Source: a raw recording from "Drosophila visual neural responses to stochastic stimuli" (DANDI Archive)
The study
The authors altered ion channel expression in single cell types of the motion-detection circuit of living fruit flies, to ask how the timing of excitatory and inhibitory inputs sets the speed tuning of motion detection. T4 (light edges) and T5 (dark edges) are the direction-selective cells; T4 receives excitation from Mi1 and Tm3 and inhibition from Mi4 and CT1.

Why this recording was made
It is one of many, from control and manipulated flies watching visual stimuli. By its label (T4T5_GC6f_TNT) this female is a genetic control: tetanus toxin transgene with no target cell type. T4 and T5 in the optic lobe express GCaMP6f (brighter when calcium rises), imaged by two-photon at 930 nm. Left: fluorescence, fixed contrast. Right: dF/F against each pixel's 25th percentile in the clip, from -41.8% (black) to +298.7% (white), dim pixels damped. The clip covers 0 to 59.69 s in 195 frames, about 0.31 s apart, each averaging 4 raw frames (780 of 12762), assuming 13 Hz. Which stimulus was shown, and when, is not stored; scale is not recorded. Frames appear already motion-corrected, so black margins and jumps can occur; stripes or uniform flicker are probably stray stimulus light. The clip was not chosen for its content and may be uneventful.

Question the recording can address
Does T4/T5 calcium fluorescence change during this minute, and if so where and when, as distinct from movement or stray light?

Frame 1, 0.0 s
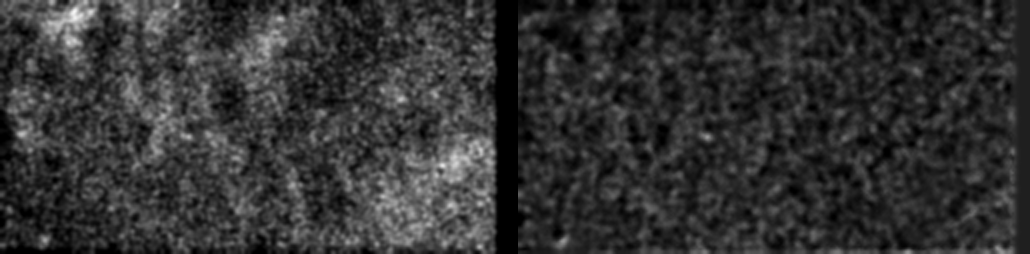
T4 and T5 neurons compute the direction of visual motion in the fly's optic lobe. Each T4 cell combines excitation from Mi1 and Tm3 with inhibition from Mi4 and CT1 arriving from neighbouring points in visual space, so a light edge moving one way depolarises it strongly and the opposite direction much less; T5 does the equivalent for dark edges. From other work, their axons sort by preferred direction into four lobula plate layers, so motion in one direction should raise calcium in a particular layer. The study asks how input timing sets speed tuning. In this control the tetanus toxin transgene has no target cell type, so the circuit should be releasing transmitter normally.

At this moment the T4/T5 processes appear close to resting calcium. GCaMP6f outlines patchy, dim neuropil, brightest near two opposite corners, which probably reflects denser processes or stronger expression as much as activity. The dF/F map has only fine grain, with no coherent patch or layer above baseline, and the close-up shows the same speckle, consistent with photon noise. Individual cells and layers cannot be identified here. A quiet frame could mean no motion on the screen, or motion these processes do not prefer.

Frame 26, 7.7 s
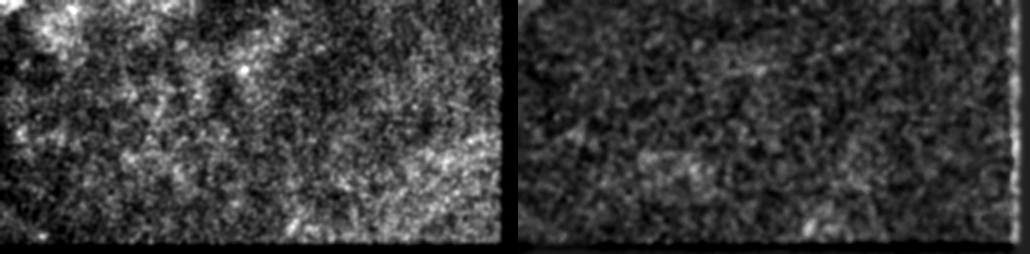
The T4/T5 processes show only scattered early signals, then several separate patches brighten together at 7.7 s. At 0.3-0.6 s small groups light at the edge of the field during one of the brain's larger shifts, so refocusing is a strong alternative there; a compact spot flashes at 2.2 s, and the processes then rest until 7.4 s. At 7.7 s one broad patch lies in the neuropil away from the striated region and a smaller, stronger one at the edge of the field beside it, with a fainter streak elsewhere. Local groups of processes may be responding to motion in their part of visual space, since the map is patchy rather than uniformly raised as stray light would make it.

However, the brain also shifted around this moment, as the moved image margins show, so new processes entering the focal plane could produce the same pattern. A following event in neighbouring processes would favour calcium.

The bright corner beside the edge patch resolves into thin curved parallel strands, probably bundled neurites. Faint matching lines in the dF/F map at 5.2 s suggest these strands slid slightly rather than fired.

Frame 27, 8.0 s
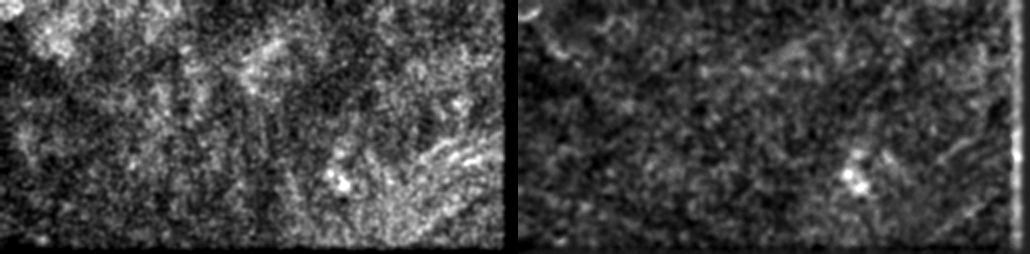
A small cluster of T4/T5 processes beside the striated bundle becomes the brightest dF/F in the field within one 0.31 s frame. Its site was already faintly raised at 7.7 s, when the edge patch peaked, so activity passes from the edge of the field to neighbouring processes along the bundle, as an edge crossing adjacent points of visual space would make it. T4/T5 cells are retinotopically organised (PMC8769539). Its three compact spots, with a weaker streak alongside, resemble swellings along neurites, and GCaMP6f can rise this fast.

The bundle's strands also sharpen and leave thin dF/F lines, and the bright corner structure gains an outlined edge, signs that the tissue shifted or changed depth. Bright processes entering the focal plane could therefore contribute. Nearby landmarks moved far less than the distance between this cluster and the edge patch, so the cluster is not that patch carried sideways. The patch in the neuropil away from the bundle has largely faded. If the next group to brighten lies farther along the same path, calcium becomes likelier.

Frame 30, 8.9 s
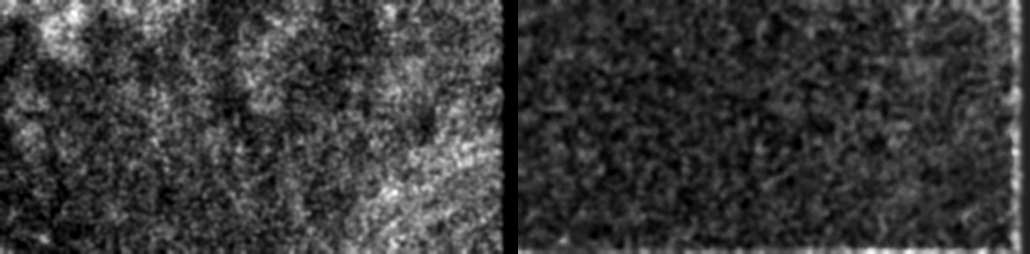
The T4/T5 response crosses the field in under a second and the processes return to near baseline. As the cluster beside the striated bundle weakens at 8.3 s, compact groups brighten farther on, up to the opposite edge of the field, and these dim through 8.6 s to little at 8.9 s. Edge patch at 7.7 s, cluster at 8.0 s and far groups at 8.3 s form one ordered advance, as successive calcium entry into neighbouring retinotopic processes would give. The active region travels much farther than the brain moves, so sideways movement cannot carry it.

The cluster falls to under half in one frame and to baseline by 8.6 s. That is fast but not excluded for calcium: the related sensor jGCaMP7f halves in about 0.28 s in fly L2 cells (PMC10060165). In another control fly of this dataset, T4/T5 signals are also strongest at 7.7-8.9 s, which suggests a shared stimulus rather than this brain's own movement. The bundle's strands blur and the image margin shifts during the episode, so a change of depth may still shape the signal.

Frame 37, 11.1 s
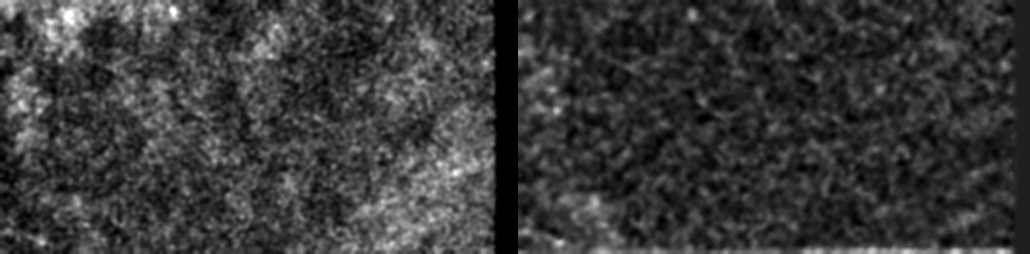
The T4/T5 processes stay near resting calcium for about two seconds, then two groups on the side of the field away from the striated bundle brighten together at 11.1 s. One lies along the edge of the field and the other in the corner nearest it. Both are modest, grainy rises in dF/F that coincide with brighter raw fluorescence and are absent at 10.8 s. Their patchiness argues against stray light, and they may be local groups of processes taking in calcium, perhaps in response to motion in their part of visual space.

The tissue drifts slowly sideways from 8.9 to 10.5 s with only faint lines along the bundle, so such drift alone does not create patches. The image margin barely moves as these two appear, which makes calcium somewhat more plausible than at 7.7-8.0 s. However, the bundle's strands look softer, so a depth change remains possible. One frame cannot settle it; a gradual decay would support calcium.

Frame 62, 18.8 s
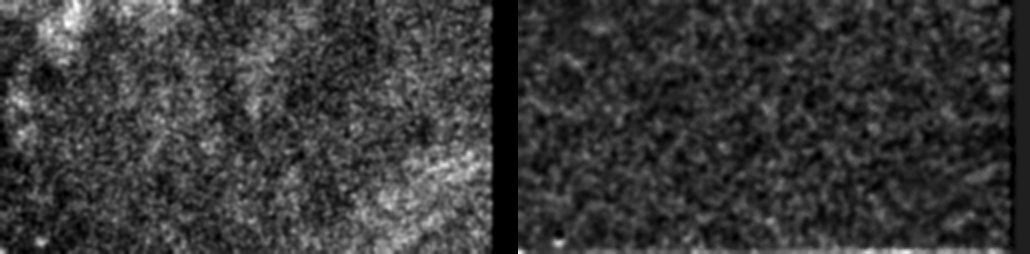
The T4/T5 processes end their 11.1 s response over one more frame, then rest through 18.8 s. At 11.4 s the group along the edge has nearly gone, while the corner group stays equally strong and condenses into a compact spot before vanishing at 11.7 s. The brain shifts between 11.1 and 11.4 s, so the persistence of this group through that shift favours local calcium entry over one lucky focal plane, though the narrowing may partly be refocusing. Weak, diffuse rises elsewhere at 11.7-12.0 s barely exceed the grain.

Afterwards no group rises above the fine grain in any frame, while the bundle's strands sharpen around 17.5 s and soften again by 18.8 s, leaving faint parallel lines. This fits slight tissue movement, and shows that such movement need not create broad patches. A compact spot near one corner, probably a swelling or a process seen end-on, stands out in dF/F at 18.8 s, but it was already visible in raw fluorescence and could simply have shifted.

The quiet probably means little effective motion drive for these processes.

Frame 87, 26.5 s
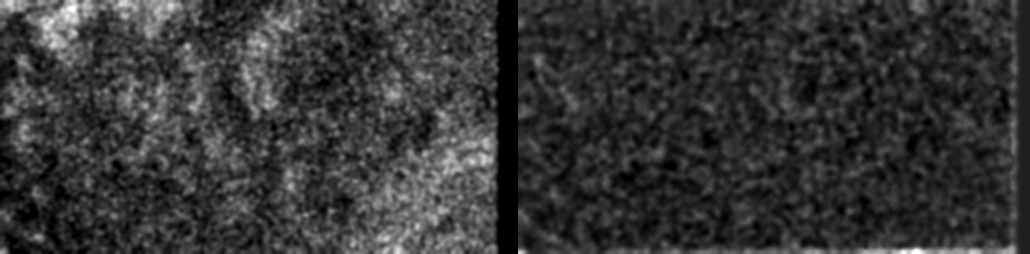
The T4/T5 processes rest until about 23 s, then give weak, brief local signals, the clearest in the curved process of the central neuropil. At 24.9 s a small spot lights in the central neuropil. At 25.2 s faint rises appear in a patch away from the striated bundle, in a small spot that is also bright in raw fluorescence, and at the bundle's outer end. The lower end of the curved process then brightens in raw fluorescence and dF/F at 25.8 s and fades over about a second, which fits calcium being cleared after a local transient.

The tissue was displaced from 24.0 s and slid back just as the curved process brightened, so newly focused processes remain a real alternative for its onset and for the rises at 25.2 s. Its graded fade continues after the tissue has settled, which a single jump in focus would not give. The compact corner spot fades and returns between 18.8 and 21.2 s, then is lost as the tissue moves, which supports displacement rather than firing. Nothing here indicates a sustained or layer-wide motion response.

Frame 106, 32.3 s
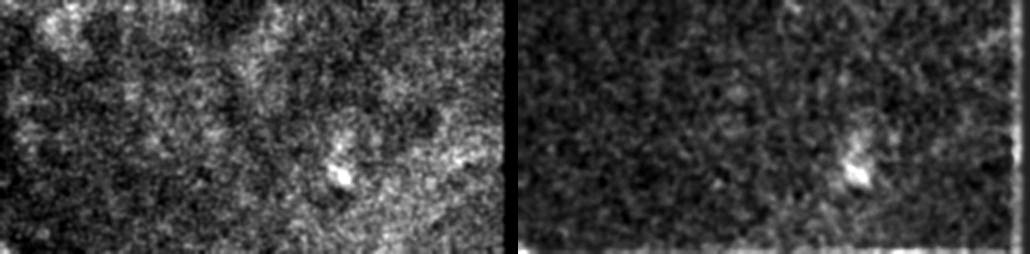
The T4/T5 processes now give a sustained, ordered response: groups along the edge of the field light up one after another toward the striated bundle. After quiet until 28.3 s, activity begins at 28.6 s and by 28.9 s two joined spots in neuropil away from the bundle and compact spots at the field's edge are bright. The neuropil spots stay lit to 30.2 s and return weakly afterwards. A new edge group appears at 30.5 s, is strong from 30.8 s and peaks at 31.7 s. Activity then steps nearer the bundle at 32.0 s and into a bright cluster beside it at 32.3 s.

The last two sites are the same ones that lit at 7.7 and 8.0 s, in the same order, 24.3 s earlier. Chance refocusing would not repeat place, order and timing so closely, so calcium driven by a repeated stimulus is the better explanation. An edge crossing visual space would recruit retinotopic processes in this way. The edge group holds for more than a second while the bright corner and bundle barely move; the final step comes with a shift of only a few hundredths of the distance travelled.

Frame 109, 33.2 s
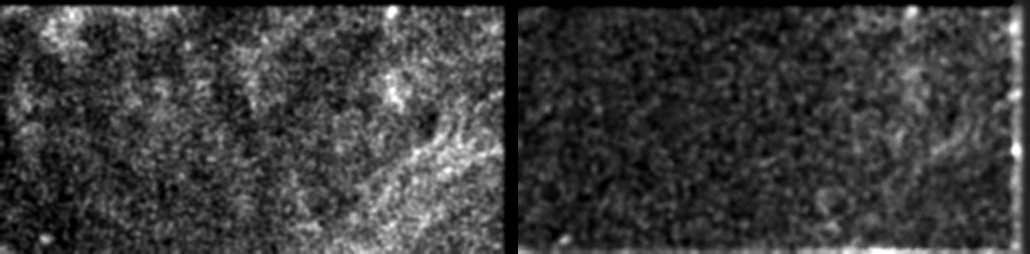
The T4/T5 response continues past the cluster beside the striated bundle and reaches the opposite edge of the field. The cluster weakens in graded steps, keeping a column of swellings at 32.6 s and a diffuse remnant at 32.9 s, and is gone by 33.2 s. As it fades, several spots brighten along the far edge at 32.9 s, and at 33.2 s a compact edge spot and a diffuse patch of neuropil near the bundle remain. Calcium entry passing to neighbouring retinotopic processes while the earlier ones clear theirs fits this overlap.

The far groups include the sites that lit at 8.3 s, so the whole path from one edge, past the bundle, to the other edge has been repeated about 24.3 s later, somewhat more slowly. That makes a repeated moving edge a plausible cause, although the stimulus is not recorded. The image margin jumps at 32.6 s and the bundle's strands sharpen at 33.2 s with dF/F lines, so refocusing probably adds to the thin lines and to some of the weaker spots.

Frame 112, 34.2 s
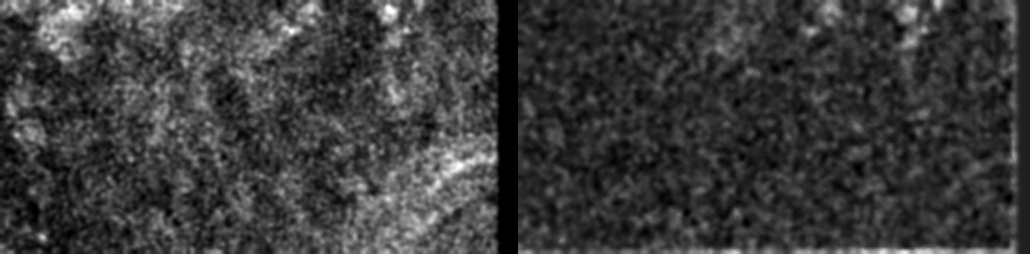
Small groups of T4/T5 processes brighten and fade in turn, as before, without joining into a layer-wide response. The compact edge spot persists to 33.5 s, when a patch of neuropil near the bundle's inner side also brightens. By 33.8 s both have weakened, while a patch farther from the bundle peaks. That patch is fading at 34.2 s, as the edge spot recovers with an extension beneath it and a separate group lights up along the same edge.

Local calcium transients in different retinotopic positions could produce this, but the order is not a steady advance across the neuropil. The focal plane is probably changing too: a ring around a dark core, perhaps a neurite or trachea in cross-section, appears at 33.5 s and is lost by 34.2 s, while the bundle's fine strands give way to one sharper curved strand. The edge spot's recovery, with only slight drift, makes calcium plausible there, but refocusing remains possible.

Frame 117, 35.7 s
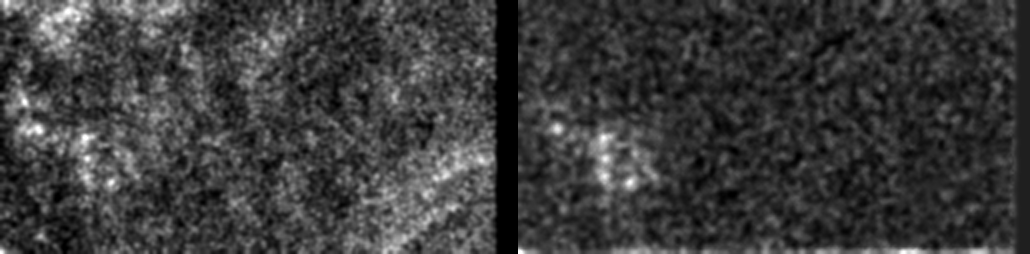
Neighbouring groups of T4/T5 processes light up in sequence, now on a different path from the advance that passed the striated bundle. The edge spot lasts to 34.5 s and is nearly gone by 34.8 s, when a diffuse patch appears in neuropil between the bright corner and the centre. Activity then moves at each step farther from the bundle, gaining contrast until 35.7 s, when it resolves into a cluster of compact spots, probably axonal or dendritic swellings, with a smaller group beyond it.

Successive calcium entry into adjacent retinotopic processes fits this best, as a moving edge could produce, though the stimulus is unknown. A second path could reflect an edge moving in another direction, or a different T4/T5 subtype. The brain shifts by only about one percent of the distance the patch travels, so sideways tissue movement cannot carry it. Each site dims within about 0.3-0.6 s, as a fast calcium indicator can. The bundle's strands change only slightly, so a depth change could shape the sequence but is unlikely to create it.

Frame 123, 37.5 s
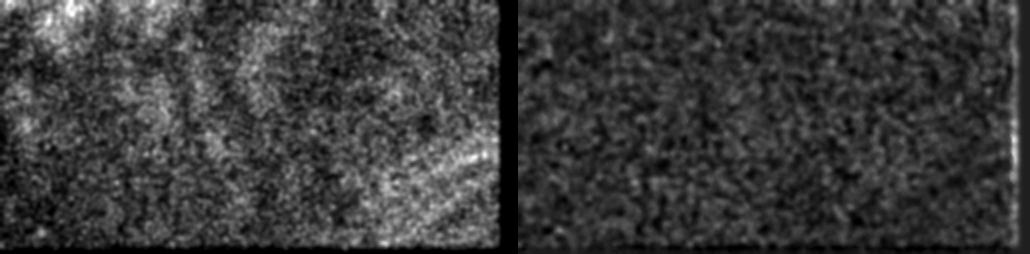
The T4/T5 processes finish the travelling response and settle back to resting calcium. The cluster of swellings seen at 35.7 s falls to a faint, diffuse rise over the same neuropil by 36.0 s and is gone by 36.3 s, while the image margins hold still. A halving in about one frame is compatible with calcium clearing from these processes: a related sensor halves in about 0.28 s in fly L2 cells (PMC10060165). The compact spots vanish before the diffuse signal, so slight defocus may add to the loss.

The sequence does not clearly continue beyond the cluster. Instead, the curved process in the central neuropil brightens weakly at 36.0-36.3 s, joined at 36.3 s by a small spot at the field's edge. Both lose nearly all their dF/F by 36.6 s, so these are at most brief local transients.

The tissue then shifts between 36.9 and 37.5 s without creating any patch, so displacement alone need not mimic a response. The quiet since 36.6 s probably means weak or non-preferred motion drive, but the stimulus is unknown.

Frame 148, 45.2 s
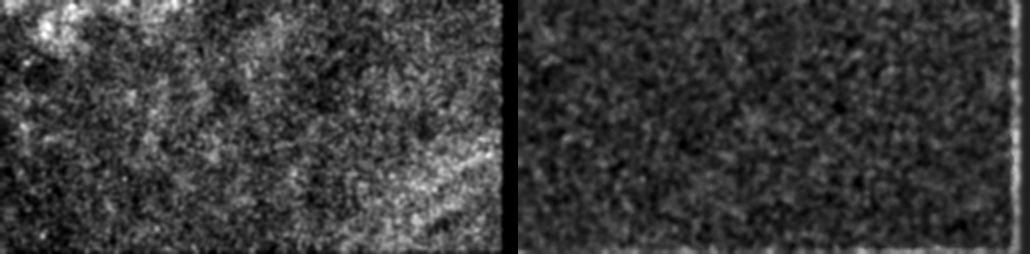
The T4/T5 processes remain near resting calcium, with no group standing clearly above the dF/F grain in any frame from 37.5 to 45.2 s. The only strong rise, a line along the image margin that has extended to a second margin by 45.2 s, is tissue moved into pixels that are usually empty, not calcium entry.

The brain is still moving slightly. The bundle's strands sharpen at 38.8 s with faint dF/F lines, blur by 42.8-44.0 s and return at 45.2 s, while the curved central process loses definition. Slow depth changes probably explain this, and here they produce no compact patches like those at 28.9-35.7 s, which strengthens the calcium reading of that episode.

Activity concentrated there and then quiet could mean the motion drive paused or became non-preferred. The other control fly that was active when this one was, at 7.7-8.9 s, is also quiet from about 38.5 to 46 s, which favours a shared pause in effective stimulation, though the stimulus timing is not recorded.

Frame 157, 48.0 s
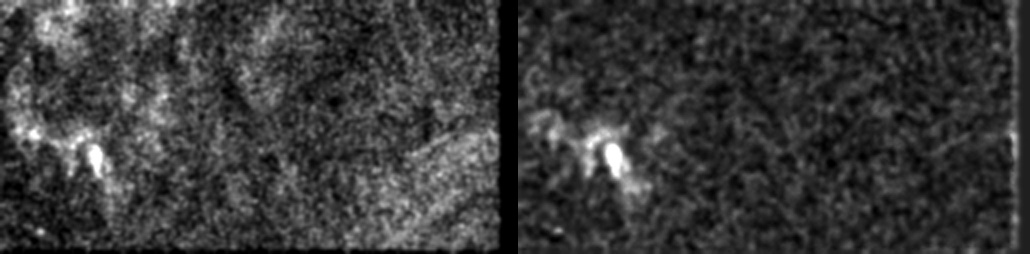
The T4/T5 processes end their quiet with another response that advances away from the striated bundle, over nearly the same path as at 34.8-35.7 s and 12.3 s after it. They stay near resting calcium to 46.8 s. Small spots appear at 47.1 s and a diffuse patch with spots at 47.4 s. At 47.7 s an elongated body farther on saturates the dF/F scale, and by 48.0 s it is still saturated and has gained an arching branch, a tail and weaker signal out to the field's edge.

The body's site was already faintly raised at 47.4 s, so it probably gained calcium in place, and activity then spread into its branches and neighbours. The signal travels much farther than the brain shifts, and the repeat of path and timing supports drive by a recurring stimulus, perhaps a moving edge. The body may be a large swelling or thick neurite of one strongly driven cell. The bundle's strands were soft when the body first appeared and sharpened only at 48.0 s, so refocusing may add crispness to the branches but does not explain the body.

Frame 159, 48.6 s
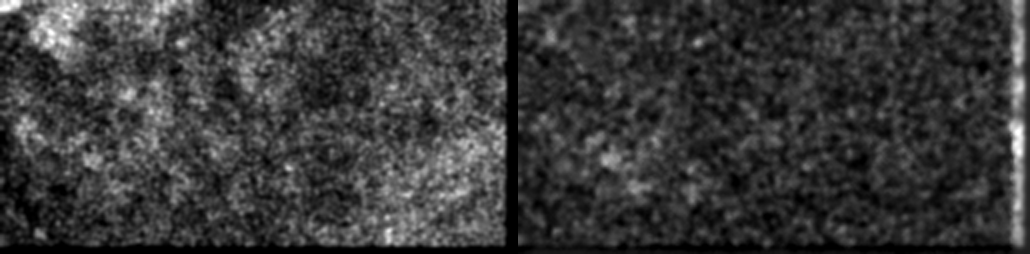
The strongly driven T4/T5 processes are probably clearing calcium now, with no sign that excitation passes to a further group. The elongated body drops from near the top of the dF/F scale at 48.0 s to a still clear spot at 48.3 s and a weak one at 48.6 s, in nearly the same place, so it loses half its signal in roughly 0.5 s. Its arching branch and the signal toward the field's edge fade more quickly, while the tail keeps a distinct spot at 48.3 s before also dimming. This graded loss in place, with a residue, fits calcium extrusion and buffering after brief drive.

The tissue slides slightly and the bundle's strands soften, so defocus probably steepens the decline. The rise along the image margin is displaced tissue. The rate is in the range of a fast indicator in fly visual neurons: the related sensor jGCaMP7f halves in about 0.28 s in L2 cells (PMC10060165). A brief passing edge could explain the response, but the stimulus is unknown.

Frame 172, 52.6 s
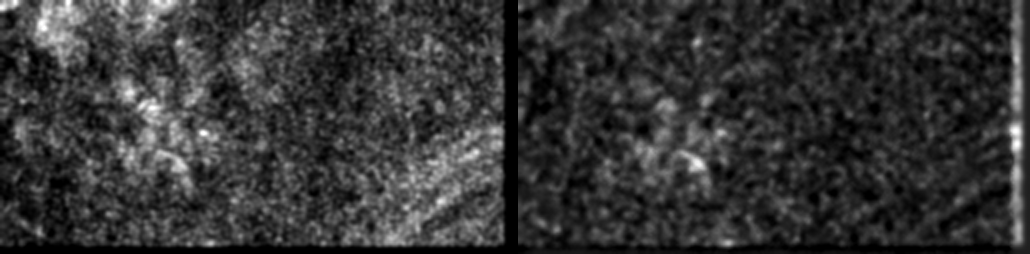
The T4/T5 processes rest for most of three seconds, then a new local group probably takes in calcium. The residue of the 48.0 s response sinks into the grain by about 49.5 s. A few weak spots appear at 50.5-51.1 s in the neuropil away from the striated bundle, and are gone by 51.7 s. The new group is first seen faintly at 52.3 s, and at 52.6 s several spots and a short hooked process stand out together in the neuropil between the bright corner and the centre, in both raw fluorescence and dF/F. The hook may be one neurite or terminal of a more strongly driven cell.

The group lies nearer the bundle than the body that fired at 48.0 s, so it is a separate response and not a continuation. A build-up over two frames while the tissue moves only slightly favours calcium. The bundle's strands also sharpened at 49.8 s, during a larger displacement, without producing such a cluster. They are very sharp at 52.6 s, however, so refocusing may add to the crispness of these processes. A moving edge could be starting another sweep, but the group has not yet moved.

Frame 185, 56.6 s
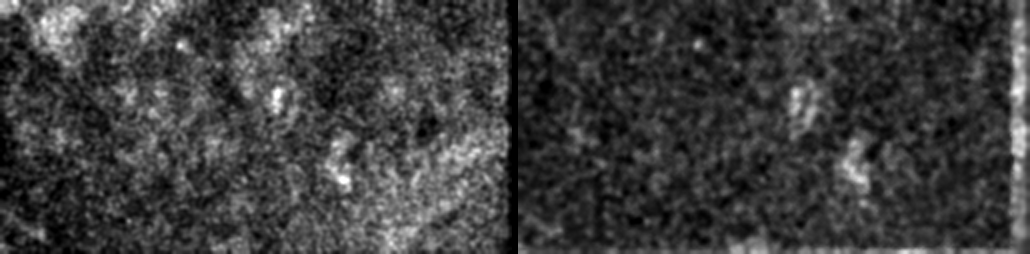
The T4/T5 processes between the bright corner and the centre peak and then stay active for about two seconds, and activity passes to the field's edge beside the striated bundle. The group is strongest at 52.9 s, when a chain of compact spots, probably swellings, lights from near the bright corner to the centre. It breaks into scattered spots by 53.5 s, keeps a streak at 53.8 s and weaker spots at 54.8 s. As it fades, a group at the edge beside the bundle is bright at 53.5-53.8 s, at the site that lit at 7.7 and 32.0 s. Local calcium entry into neighbouring processes fits this turnover.

At 55.4 s a compact spot near the far edge and a thin corner neurite show briefly. After near-quiet, two compact groups brighten at 56.6 s in raw fluorescence and dF/F. One lies beside the curved central process; the other, nearer the bundle, is the site of the 8.0 and 32.3 s clusters, lit a third time at the same 24.3 s spacing. The image margins shift at that moment, so refocusing may contribute, but the timed return to one place makes a repeated stimulus the better explanation for that group.

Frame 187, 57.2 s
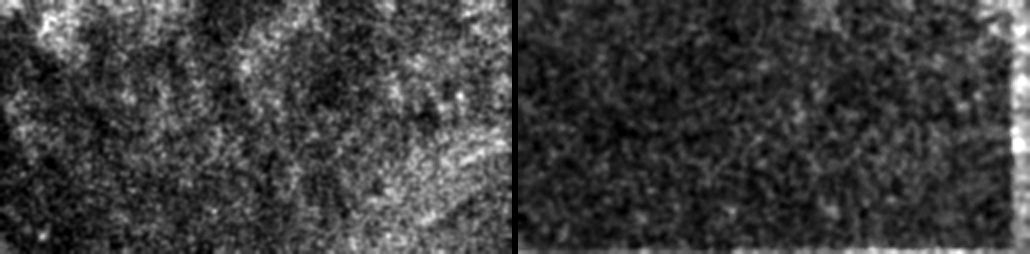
The two groups of T4/T5 processes that lit up at 56.6 s return to near resting calcium within about 0.6 s, leaving faint, diffuse residues in place at 56.9 s that are lost in the grain by 57.2 s. A small spot near the bright corner fades with them. Calcium clearance after a short shared drive would leave such residues, as after 48.0 s. By 57.2 s weak spots appear in the neuropil toward the far edge of the field, at a site that also lit at 8.3-8.6 s. This could be the same advance past the striated bundle seen at 7.7-8.6 and 32.0-33.2 s, now much weaker.

However, the bundle's strands and the bright corner sharpen at 56.9 s as the signals collapse, and tissue slides farther into the image margin, which explains the strong rise there. Refocusing therefore probably shapes this episode, and the continuation at 57.2 s is uncertain. The group nearer the bundle is better supported as calcium, because it returned to the site of the 8.0 and 32.3 s clusters at the same interval. The upper group has no such repeat in this clip.

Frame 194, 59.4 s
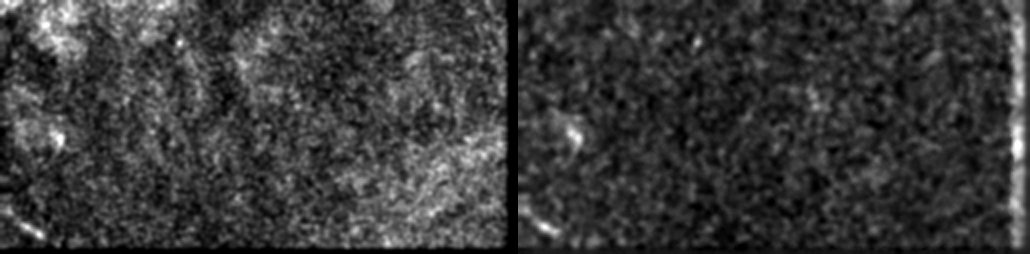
The T4/T5 processes near the far end of the bundle side carry weak spots until about 58.8 s, then two small sites on the opposite side of the field, far from the striated bundle, light up together at 59.4 s. The weak spots recur at the place that lit at 8.3-8.6 s, while tissue stands displaced into the image margin, so calcium and refocusing both remain possible for them. Of the new sites, one is a compact spot beside a diffuse patch, probably a swelling, and the other a short, thin streak in the nearby corner, probably a neurite. The patch around the swelling was faintly raised at 58.8 s but hardly stood out at 59.1 s, so no steady build-up leads into this.

Both sites had appeared together at 55.4 s, and the corner neurite was visible in raw fluorescence for much of 54.8-56.6 s. It is therefore a standing process that comes in and out of view, and refocusing is a strong explanation for it, since the image margins also shift between 59.1 and 59.4 s. The swelling could be the same, or could take in calcium briefly. With one frame showing the new pair, I cannot separate drive from refocusing here.

